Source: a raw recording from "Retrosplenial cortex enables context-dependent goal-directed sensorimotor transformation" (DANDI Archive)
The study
Thirsty head-fixed mice lick for water after a brief whisker deflection, rewarded only during one of two background noises; licking after a tone is always rewarded. The authors ask how context changes cortical activity flow from sensation to movement.

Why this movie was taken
One of many session recordings, not chosen for its content. Awake mouse PB187, left dorsal cortex, widefield through the cleared skull; jRGECO1a (brighter = more population calcium; no single cells). Line inferred as VGAT-ChR2, in which blue light excites inhibitory neurons. One dF/F panel, -2.5% (black) to +10.7% (white), each pixel's 25th percentile subtracted; anterior right, lateral up, midline at bottom; about 4.4 x 3.5 mm. Four 5 s trials are joined (jumps at 5, 10, 15 s); 0.1 s per frame (5 averaged), smoothed. Whisker-rewarded noise throughout. Stimulus/first lick, all with water: whisker 1.0/~1.3 s; tone 6.0/~6.3 s; whisker 11.0/~11.2 s; tone 16.0/~16.3 s. Laser lasts 1 s from each stimulus, at x,y (% from left, top): 38,17; 16,60; off-left control site; 27,17. A bright laser spot is artefact, not firing. Blood volume and movement also alter brightness, uncorrected; the top right corner is outside the brain.

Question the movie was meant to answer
Where and when does cortical signal change around stimulus, licking and laser, and does it differ between trials?

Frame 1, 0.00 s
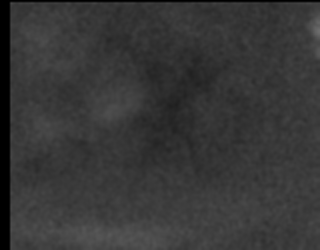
The movie shows the left dorsal cortex of an awake, thirsty mouse. Somatosensory areas, including whisker barrel cortex, lie laterally and toward the back, with auditory cortex at the posterolateral edge of the view; retrosplenial cortex lies along the posterior midline, and motor and premotor areas lie toward the front. jRGECO1a reports pooled calcium from many neurons and their processes, so brightness follows local population activity, mixed with blood-volume and movement effects. From other work, a whisker deflection first excites primary and secondary whisker somatosensory cortex, then engages whisker motor cortex and, when the animal licks, frontal tongue-jaw areas (PMC8285666). A tone enters through auditory cortex yet leads to the same lick. Blue light should drive inhibitory neurons and silence pyramidal cells, testing whether a site is needed on this route; such silencing can spread more than a millimetre (PMC6892606).

One second before the first whisker stimulus, the cortex is in a quiet but not uniform waking state. Signal is near baseline nearly everywhere, slightly higher in a mid-posterior patch, probably barrel cortex, and along the posterior midline, probably retrosplenial, and lower in a central band. These weak differences probably reflect ongoing spontaneous activity or slow blood-volume changes. No strong sensory or motor response is visible; the bright far-right edge lies near non-brain tissue.

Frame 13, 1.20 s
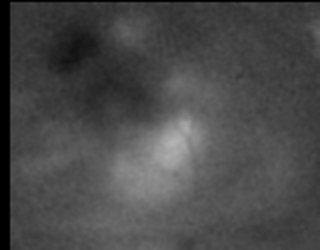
By about 0.2 s after the whisker deflection, just before the first lick near 1.3 s, the cortex has passed from a brief whisker response into a strongly uneven state. In the frame that spans stimulus onset, a compact focus appears at whisker barrel cortex while most of its surroundings fall; it is largely gone by 1.2 s. This is probably the sensory volley, cut short or overtaken by the light.

Lateral cortex drops in the same frame, from about 1% above baseline at 0.9 s to 1–2% below it by 1.1–1.2 s. The trough is deepest in probable auditory cortex behind the laser site and reaches across lateral somatosensory cortex. Because it starts with the light and not before, light-driven inhibitory neurons silencing pyramidal cells explain it well. The small lateral bright spot is laser light, not firing.

By 1.2 s a large medial territory, probably limb sensorimotor and adjoining parietal cortex, becomes the most active region; movement or lick preparation could drive it as well as whisker input. Frontal cortex rises only faintly so far. Tongue-jaw cortex, active spontaneously at 0.8 s, dips at 1.0–1.1 s before rising. A brief orofacial reduction follows whisker input in a delayed-licking task (PMC8285666), but here fading of that patch or spreading inhibition could explain it.

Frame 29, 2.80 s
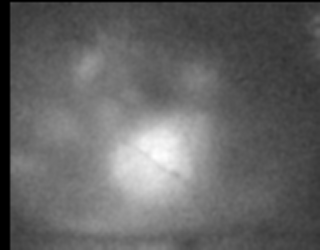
Once licking begins, cortical activity shifts from the medial territory to a frontolateral focus, probably mouth-tongue sensorimotor cortex. This focus is clear by 1.3 s and lasts to about 2.4 s, with a fainter spread toward frontal motor areas; tongue and jaw commands, touch and water could all contribute. The medial response meanwhile fades almost to baseline by 2.0 s, so it does not simply follow the orofacial activity.

Probable auditory cortex and lateral somatosensory cortex stay depressed through the laser second, and the trough deepens toward the front. It then lifts abruptly: the deepest part recovers from about 2% below baseline to near baseline within 0.1 s of light-off. Onset and release both locked to the light strongly support inhibition rather than a chance trough.

By 2.8 s the medial territory has surged to its strongest level yet and a small focus rises near the former trough, while orofacial signal wanes. Rebound from inhibition, known to follow such silencing for hundreds of milliseconds (PMC6892606), may explain the lateral focus; the medial surge, beyond the deepest trough, is perhaps limb or body movement after reward. Without movement records, neither is established.

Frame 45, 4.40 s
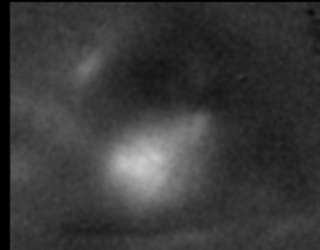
Well after the laser has ended, the medial cortex, probably limb sensorimotor, works in separate bouts. The surge peaks at 2.9 s, subsides by 3.3 s without reaching baseline, restarts in the posterior part by 3.6 s, spreads forward and laterally to a second peak near 4.0 s, then weakens by 4.4 s. This regrowth suggests renewed drive rather than slow indicator decay, perhaps from limb or postural movement with sensory feedback. The orofacial focus meanwhile dwindles to near baseline, so the medial bouts do not depend on strong tongue-jaw activity.

Lateral somatosensory cortex between barrel and orofacial areas becomes relatively low at 3.1–3.4 s but stays slightly above baseline; only by 4.4 s does it fall below, together with frontal cortex. No light is on, so spontaneous or movement-linked suppression, or blood and movement effects, can lower this signal too. A calcium-insensitive recording from another mouse shows comparable lateral falls around licking.

The small posterolateral focus persists throughout, longer than brief rebound would predict. It lies between the expected auditory and secondary whisker somatosensory areas, behind barrel cortex, so sounds of the animal's own movement or whisker feedback are both possible.

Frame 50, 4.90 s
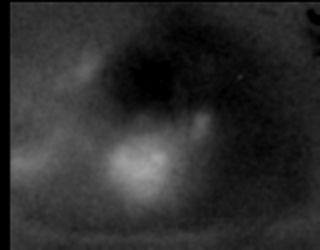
The medial bout is winding down unevenly while posterior cortex briefly becomes active. The medial territory, probably limb sensorimotor, stays strong until about 4.6 s and then weakens. Its forward-lateral part fades earlier, leaving a small isolated focus, perhaps a separate limb representation. A posterior patch, probably visual or parietal association cortex, rises to a peak near 4.7 s and then eases; a shift in arousal or movement is one possible cause. The posterolateral focus weakens but is still visible at 4.9 s.

Lateral somatosensory cortex lifts briefly at 4.6 s, then sinks to the display floor by 4.9 s, with frontal cortex also low. Since the laser went off almost 3 s earlier, direct light-driven inhibition cannot explain this; reduced firing or a delayed blood-volume rise absorbing fluorescence could. Part of the 4.5–4.6 s swing is brain-wide and extends to non-brain tissue, so movement or optics probably contributes, but the later opposing regional changes need more than one global factor.

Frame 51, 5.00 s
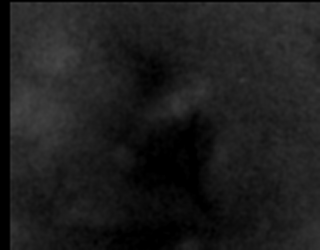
The cortex is now at the start of a different trial, one second before a tone, so the medial bout did not collapse in 0.1 s. The recording jumps here, and how that bout ended was not captured.

This new waking state is quieter and arranged differently. The medial territory, probably limb sensorimotor cortex, was the most active region and now lies below baseline, near the display floor, as does part of the cortex near the midline. Reduced limb or postural drive before the trial could explain this, though blood volume could also lower the signal. Posterior and posterolateral cortex sit slightly above baseline, and a faint strip, probably somatosensory, borders the medial trough. Only a small remnant of low signal marks the earlier lateral trough.

With no light or stimulus yet, these lows again show that troughs alone do not indicate laser inhibition. The tone response must be judged against this trial's own baseline: a medial rise could be partly recovery from a low start.

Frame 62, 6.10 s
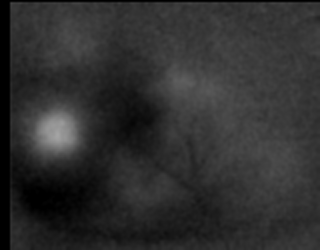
Within about 0.1 s of tone and laser onset, before the first lick near 6.3 s, the cortex is first lowered and then reorganised. Posterior cortex around the laser site, probably visual, had held a mild spontaneous patch just before the stimulus. In the frame that spans light onset, signal falls across posterior cortex, barrel cortex and the medial limb territory, which drops to the display floor; only a small patch near auditory cortex stands out, perhaps the tone response. By 6.1 s the trough has contracted to posteromedial cortex beside the bright laser spot, plus a central remnant around barrel cortex. An abrupt fall at light-on fits inhibition, which can spread well beyond the lit spot, more readily than a chance trough, although the medial part was already low.

Meanwhile the medial limb territory returns to about baseline, a lateral sensorimotor focus appears, and frontal cortex brightens broadly. Tone-evoked arousal and lick preparation could drive this, though scattered laser light may add to the diffuse part.

Before the tone, somatosensory activity waxed around 5.4 s and drifted backward, while the medial trough shrank. Dark branching lines, probably vessels, within it suggest that blood absorption contributed, so some of the medial rise may be recovery.

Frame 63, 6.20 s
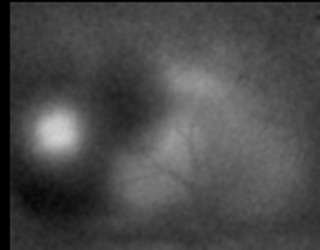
Around 0.2 s after the tone, just before the first lick near 6.3 s, sensorimotor cortex is recruited broadly. The medial territory, probably limb cortex, climbs well above baseline in two adjoining patches. The lateral sensorimotor focus strengthens and extends forward, and frontal motor cortex brightens with it. The medial rise now exceeds what recovery from its low start would explain. Vessels stand out as dark lines against the brightening tissue, so much of the gain probably comes from calcium in the neuropil between them.

The medial territory also led before licking in the whisker trial, so shared arousal, posture or lick preparation is at least as plausible as whisker input; different laser sites limit that comparison. Frontal recruitment is clearer here.

Posteromedial cortex beside the laser stays below baseline, consistent with continuing local inhibition, while the separate central trough shrinks. The brighter laser spot and faint field-wide lift suggest that more scattered light adds to the diffuse component, but not to the sharply patterned response.

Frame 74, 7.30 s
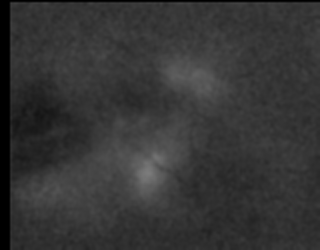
Licking now drives a frontolateral focus, probably tongue-jaw sensorimotor cortex. It peaks near 6.4 s, just after the first lick, and remains faintly active at 7.3 s. Both the tone and whisker trials show such a focus, consistent with a shared motor and reward phase whichever sense triggered the lick. Broad frontal recruitment also peaks near 6.4 s but fades substantially by 6.9 s while the laser spot is still strong, so loss of scattered light cannot explain all of that decline.

The medial limb territory dips by 6.6 s, rebuilds at 6.8–6.9 s and shrinks to a small focus, suggesting separate movement or sensory bouts.

Posteromedial cortex beside the laser falls to the display floor at 6.6 s, then recovers to slightly above baseline by 7.1 s as the light goes off, strengthening the case for local inhibition. The slight overshoot could be rebound. Cortex at and lateral to the site remains low at 7.3 s, perhaps from lingering suppression, blood volume or a light after-effect on the indicator.

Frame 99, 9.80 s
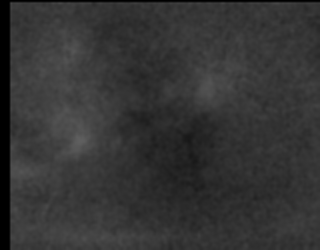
Posterior cortex at and just lateral to the former laser site, probably visual or parietal, stays suppressed long after the light ends, then becomes briefly active. Its trough deepens to the display floor by 7.7 s, eases at 8.1 s, deepens again at 8.6 s and shrinks by 9.0 s. Light-driven firing of inhibitory neurons should not itself last this long, and the uneven course argues against a simple decaying light effect on the indicator; reduced local drive is likelier. Vessels stay brighter than the tissue between them, suggesting that neuropil calcium falls, not just that blood absorbs more light.

By 9.4 s this cortex brightens broadly, then falls to a small focus by 9.8 s. Because the first trial had a similar late posterior bout, arousal or movement is as plausible as rebound.

The frontolateral focus persists to 8.6 s, probably with continued licking or orofacial feedback, then weakens. Medial limb cortex loses its focus by 7.7 s and sinks below baseline by 9.4 s, without the first trial's late surges.

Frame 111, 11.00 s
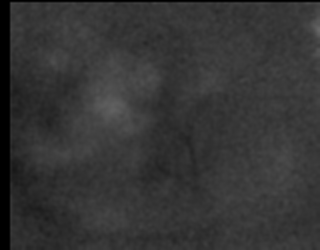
The cortex is now in a third trial, which replaces the previous one at 10.0 s; continuity across that jump cannot be assumed. Before the whisker stimulus, waking activity shifts between regions within a few hundred milliseconds. A posterolateral patch fades by 10.2 s and briefly returns at 10.9 s, while the medial territory, probably limb sensorimotor cortex, starts well below baseline and largely recovers by 10.6 s. Posterior cortex, probably visual or parietal, drops into a compact trough that eases by 11.0 s. This drop precedes the light, so spontaneously reduced drive or blood volume must explain it. A faint frontolateral patch, near the earlier orofacial focus, comes and goes around 10.8 s.

At 11.0 s, in the frame that spans stimulus onset, a compact focus rises about 2% at whisker barrel cortex, with a weaker gain toward secondary whisker cortex, while medial limb and frontal cortex have hardly moved. This is probably the whisker volley arriving in cortex: a smaller focus appeared in the same place at the same moment of the first trial, the tone trial showed none there, and the local jump exceeds the spontaneous changes before each stimulus. With light aimed off to the side, this trial is a useful comparison with the first.

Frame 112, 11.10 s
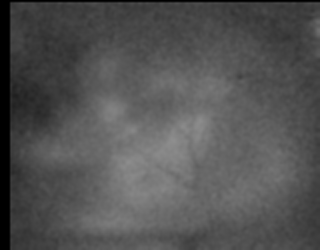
Within about 0.1 s of the whisker deflection, and just before the first lick near 11.2 s, the cortex passes from a focal barrel response to broad recruitment. The barrel focus strengthens and secondary whisker cortex rises with it, but the medial territory, probably limb sensorimotor cortex, now gains most, joined by a lateral sensorimotor strip, medial frontal motor cortex around whisker motor cortex, and the probable retrosplenial border. Vessels stay dark against the brightened tissue, so neuropil calcium probably accounts for much of this, although a faint field-wide lift could include scattered laser light or movement.

The order, whisker somatosensory cortex one frame before medial and frontal areas, fits sensory input leading wider activation, as in other whisker-lick tasks (PMC8285666). At 0.1 s per frame the path between them is unresolved. The posterolateral margin stays low, beside a posterior field that now rises.

With the light aimed off to the side, the medial rise appears again, so silencing lateral cortex is not required for it; shared arousal or lick preparation remains plausible. Frontal recruitment looks clearer than before the first trial's lick, perhaps because lateral cortex is less inhibited here, or because this lick comes sooner.

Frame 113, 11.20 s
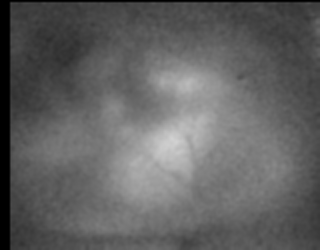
As the first lick begins, sensorimotor cortex moves rapidly from diffuse recruitment to two strong centres. The medial territory, probably limb cortex, brightens most. A lateral focus that was only a faint strip 0.1 s earlier now stands out, probably in mouth-tongue sensorimotor cortex. Tongue-jaw commands and early orofacial feedback could both drive it. Because jRGECO1a takes tens of milliseconds to report firing, and frames are averaged, some of this activity probably began before the lick, but its order relative to movement is unresolved.

A less active wedge separates the centres, and vessels cut sharply through the medial one, so this is patterned neuropil activity rather than only a field-wide lift. Frontal motor cortex also rises, but more diffusely.

The barrel focus still stands about 1% above its surroundings but hardly grows, so the whisker response is already being overtaken by lick-related activity. Posterior cortex rises out of its trough, perhaps with general arousal or movement. A separate posterolateral area, which held a small patch at 10.9 s, is losing signal instead. It lies nearest the off-target light, which may be inhibiting it: in other recordings, including one of this mouse, this margin often falls when the same control site is lit.

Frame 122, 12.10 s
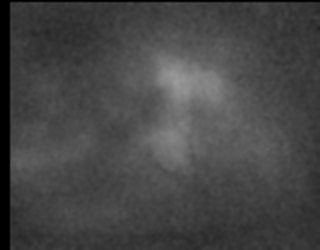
After the first lick, the balance of cortical activity shifts from the medial limb territory to the frontolateral mouth-tongue area. The medial centre peaks at 11.2–11.4 s, weakens by 11.5 s, partly revives around 11.8 s and shrinks to a compact focus. The orofacial centre stays near its peak through 11.3–11.6 s, then separates into two adjoining foci that still outlast most surrounding activity at 12.1 s. Continued tongue-jaw commands, touch and swallowing could sustain it; the two foci may be separate orofacial representations. This handover resembles the first trial, but here medial activity stays above baseline about 1 s after the stimulus.

Broad frontal recruitment declines from about 11.8 s, before light-off, so lost scattered light cannot explain all of it; the final field-wide dimming near 12.0–12.1 s could include it.

Posterolateral cortex sinks about 1% below baseline around 11.5–11.8 s and recovers within 0.1 s of light-off. Unlike the earlier posterior trough, this one developed only after the light came on. Its timing matches what the same off-target light does in other recordings, including a stimulus-free trial of this mouse, and a calcium-insensitive recording shows no consistent counterpart. Light spreading from the control site therefore probably inhibits this margin, and the trial is not free of silencing.

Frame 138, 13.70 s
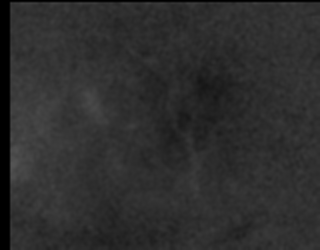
After the early lick phase, activity returns to the medial cortex, probably limb sensorimotor, which surges by 12.4 s as two patches split by a dark vessel while the orofacial foci fade. The surge weakens by 12.6–12.9 s and nears baseline by 13.2 s; a faint revival at 13.4 s is gone by 13.7 s. The first whisker trial had a similar surge, also after reward and light-off, but here the laser was aimed off to the side and the medial territory was never suppressed, so rebound from local inhibition is not needed. Limb or postural movement after reward remains plausible.

A small posterolateral focus also reappears by 12.4 s, again between the expected auditory and secondary whisker areas. It borders the margin just released from off-target light, so rebound cannot be dismissed, but in the first trial it lasted over 2 s. Movement sounds or whisker feedback are alternatives; the same region brightens after licking in a laser-free recording of this mouse.

Lateral cortex between the foci dips by 12.9 s without any light on. By 13.7 s, former orofacial and medial areas lie below baseline, and a vessel looks brighter than nearby tissue, suggesting reduced neuropil calcium or a change in blood. A posterior patch persists weakly.

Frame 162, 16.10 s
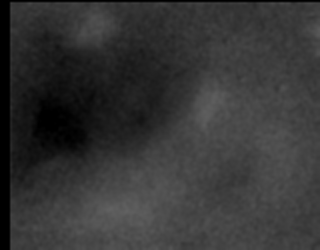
Within about 0.1 s of tone and laser onset in a fourth trial, before the first lick near 16.3 s, the cortex splits into suppressed and recruited zones. The light falls on probable auditory cortex, where the tone would arrive. In the frame that spans light onset, barrel and secondary whisker cortex drop by more than 1%, including a patch that was active at 15.7 s, and the medial territory dips too. By 16.1 s the fall is confined mainly to posterolateral and lateral somatosensory cortex. Light-driven inhibition fits this new, broad fall. The deepest posterior trough, however, lies well medial to the spot and was already present at 15.7 s, so it cannot be wholly laser-driven. A similar trough had reached the display floor at 14.5 s and largely vanished by 14.9 s, late in the third trial with no laser on, so this posterior cortex has its own large, reversible swings.

Meanwhile posteromedial cortex, the frontolateral orofacial focus and frontal cortex rise, probably through arousal and lick preparation, with some scattered light. Posteromedial cortex fell in the first tone trial, when the laser was beside it; its rise here supports local inhibition then. The tone still leads to the medial and frontal rise with light on probable auditory cortex, though one trial cannot show how fully that area was silenced.

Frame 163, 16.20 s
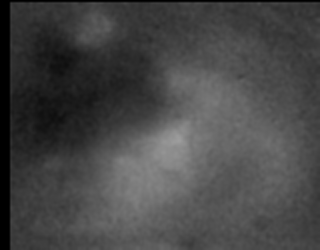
About 0.2 s after the tone, just before the first lick near 16.3 s, the medial territory, probably limb sensorimotor cortex, activates abruptly. Near baseline 0.1 s ago, it is now the strongest region, with a compact anterior focus and a broader patch behind it. The frontolateral focus widens into a band joining an arc of frontal motor cortex. The laser spot barely changes, so extra scattered light is unlikely to explain this patterned gain. Similar medial recruitment preceded the lick in all four trials, despite different cues and laser sites, which favours shared arousal, posture or lick preparation over whisker input. Light alone is not enough: a trial of this mouse with off-target light but no cue and no lick, in another recording, lacks the medial rise.

Posterolateral and lateral somatosensory cortex stay below baseline, but active cortex now encroaches on their medial and anterior border. The pre-existing posterior trough eases, while a separate low much nearer the laser, around probable auditory cortex, stays deep and becomes distinct. That shift fits local inhibition, although ongoing spontaneous swings could contribute.

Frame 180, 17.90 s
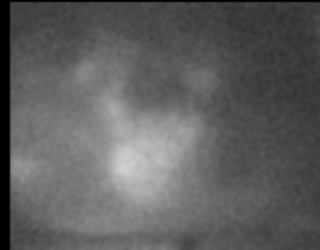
Lick-related activity gives way to a large medial bout as cortex beside the laser is released from suppression. The frontolateral orofacial focus peaks near 16.4–16.5 s, just after the first lick, then wanes to a faint spot by 17.6 s, probably as tongue-jaw drive and feedback decline. The medial territory, probably limb sensorimotor, weakens by 17.0 s, surges as two vessel-split patches at 17.3 s and is strongest near 17.8–17.9 s, while frontal cortex stays low. Similar surges followed both whisker trials, so the cue does not determine them; post-reward limb or postural movement remains plausible.

The trough next to the laser, around probable auditory cortex, stays about 2% below baseline until 17.0 s, then lifts by 1.5% within 0.1 s of light-off, strongly supporting local inhibition. Barrel cortex jumps at the same moment and shows a compact focus at 17.1 s, which fits release or brief rebound (PMC6892606). The separate posterior trough eases during the light, fitting a spontaneous swing.

By 17.9 s, posterior cortex rises broadly and a band extends laterally from the medial centre toward a posterolateral focus between the auditory and secondary whisker areas. Movement sounds, whisker feedback or arousal could contribute.

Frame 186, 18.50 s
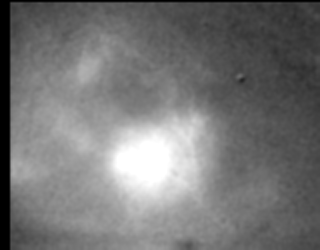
The medial cortex, probably limb sensorimotor, escalates into the most sustained strong bout of the recording so far. After a brief lull at 18.0 s, activity concentrates in its posteromedial part, reaches the display ceiling by 18.2 s and expands through 18.4–18.5 s; the first trial's bouts touched that ceiling only briefly, so true peaks cannot be ranked. An anterolateral shoulder strengthens later, from about 18.4 s. The core may be hindlimb cortex and the shoulder forelimb cortex, recruited by vigorous limb or postural movement and its feedback. A small surface mark becomes a bright-dark pair from 18.3 s, suggesting slight image displacement, which fits body movement but cannot explain so large a focal gain. Rebound is unlikely, since this cortex lies far from the laser site and the light ended 1.5 s ago.

The orofacial focus disappears by about 18.2 s, so this drive is not tongue-jaw activity. The lateral band breaks up, leaving a sharper posterolateral focus behind barrel cortex, perhaps sound or whisker feedback from movement. The trough between them is deepest near 18.1 s, then fills as posterior cortex rises broadly; arousal, or scattered fluorescence and motion, could contribute.

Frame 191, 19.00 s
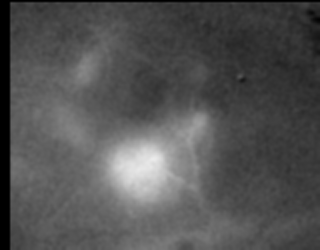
The medial bout, probably limb sensorimotor, begins to subside, but its posteromedial core outlasts the rest. The saturated core shrinks to about a quarter of its peak area by 18.7 s, holds at the display ceiling through 18.9 s and drops below it only at 19.0 s. Drive is probably weakening but continuing, as movement slows, although slow indicator decay could stretch the tail. The anterolateral shoulder fades faster, down to one small focus, so the two probable limb representations disengage separately.

Vessels beside the core turn brighter than the tissue around them, though that tissue is still above baseline. A delayed blood response, such as better oxygenated draining veins, may contribute; vessel contrast is therefore weaker evidence for a neuropil calcium fall than I suggested earlier.

Posterior cortex loses its broad rise, partly through a field-wide dimming that includes non-brain tissue. The posterolateral focus persists while lateral somatosensory cortex becomes relatively low again, near baseline, about 2 s after light-off, so direct inhibition is unlikely.

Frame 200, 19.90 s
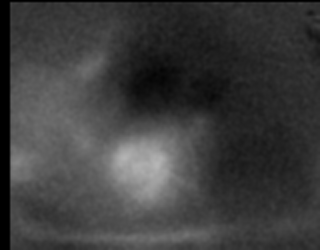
The medial bout, probably limb sensorimotor, lingers and then winds down as lateral cortex sinks. Its posteromedial core holds or slightly regains strength until 19.4 s, then dims but stays well above baseline at 19.9 s, so some drive probably continues; the anterolateral shoulder nearly vanishes. Posterior cortex, probably visual or parietal, brightens at 19.2–19.4 s with a far-posterior focus, then partly fades. Shifting arousal or self-motion input could recruit it.

The displaced surface mark disappears by about 19.8 s, consistent with body movement settling. Bright vessels fade over the same period, so displacement may explain some of the contrast I attributed to better-oxygenated blood.

The field dims by 19.6 s, but lateral somatosensory cortex falls furthest, to about 2% below baseline by 19.8 s, and the low extends into the former orofacial area. A similar late trough ended the first trial. At more than 2 s after light-off, direct laser inhibition is unlikely. Post-movement suppression is possible, but a calcium-insensitive recording from another mouse shows lateral falls of this size around licking, so blood volume or movement may account for it.

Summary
Waking mouse cortex turns a whisker or sound cue into licking on top of large ongoing fluctuations. jRGECO1a, reporting pooled neuronal calcium, showed patches drifting before every cue. After each whisker deflection, a compact focus rose first at barrel cortex (1.0, 11.0 s), brief under lateral light and clearer with light off to the side; the tone trials lacked it. Medial cortex, probably limb sensorimotor, then rose within about 0.2 s of every cue and before or around the first lick (1.2, 6.2, 11.1–11.2, 16.2 s), with frontal cortex, faintly in the first trial. A frontolateral focus, probably mouth-tongue cortex, peaked or persisted during licking (1.3–2.4, 6.4, 11.3–11.6, 16.4–16.5 s), fitting tongue-jaw commands plus touch and reward feedback. Late medial bouts followed in three trials (2.9 and 4.0, 12.4, 17.3–18.5 s), the last the most sustained; limb or body movement is a likely but unrecorded cause. Cortex near the laser fell as light came on and recovered around light-off (1.0–2.1, 6.0–7.1, 16.0–17.1 s), consistent with inhibitory neurons silencing their neighbours.

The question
The movie answers this partly. In whisker trials signal rose first in barrel cortex, then within 0.1–0.2 s in medial, orofacial and frontal cortex; in tone trials medial and orofacial rises were not separable in order at 0.1 s. Orofacial activity outlasted the early medial rise. Light-locked suppression is supported in all three on-cortex trials, including the first, where signal was above baseline until the light. Even the control site probably lowered posterolateral cortex (11.2–12.0 s, released by 12.1 s), so that trial is not free of silencing. Trials differed in starting state, trough location and late medial bouts. Cue, laser site and state changed together, with one trial each, so their effects cannot be separated. All trials shared one noise and ended in licking, so context and failed detection are untested; in another recording of this mouse, a trial with off-target light but no cue or lick lacked the medial rise.

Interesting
First, probable limb cortex produced late bouts after three of four licks, with a posteromedial core outlasting an anterolateral shoulder (18.5–19.4 s). These may be separate hindlimb and forelimb representations driven by post-reward movement. I am confident in the pattern and moderately confident in its cause; limb video and somatotopic mapping would test it.

Second, lateral somatosensory cortex sank below baseline without light, during or after medial bouts (4.4–4.9, 12.9, 19.6–19.9 s). A calcium-insensitive recording from another mouse shows similar lateral falls around licking, so blood volume or movement may be enough. The troughs are clear, their origin is not; calcium-independent reflectance imaging in this mouse with electrode recordings would separate these.

Third, posterior cortex is easily pushed down. It swings deeply by itself (14.5, 15.7 s), stayed low long after its laser ended (7.4–8.8 s), and its lateral margin follows light from the control site. The off-target effect recurs in other opsin-carrying mice and I am fairly confident of it; whether light tips posterior cortex into a lasting low-drive state is uncertain. Repeated laser-only trials, opsin-negative controls and a more distant control site would help.

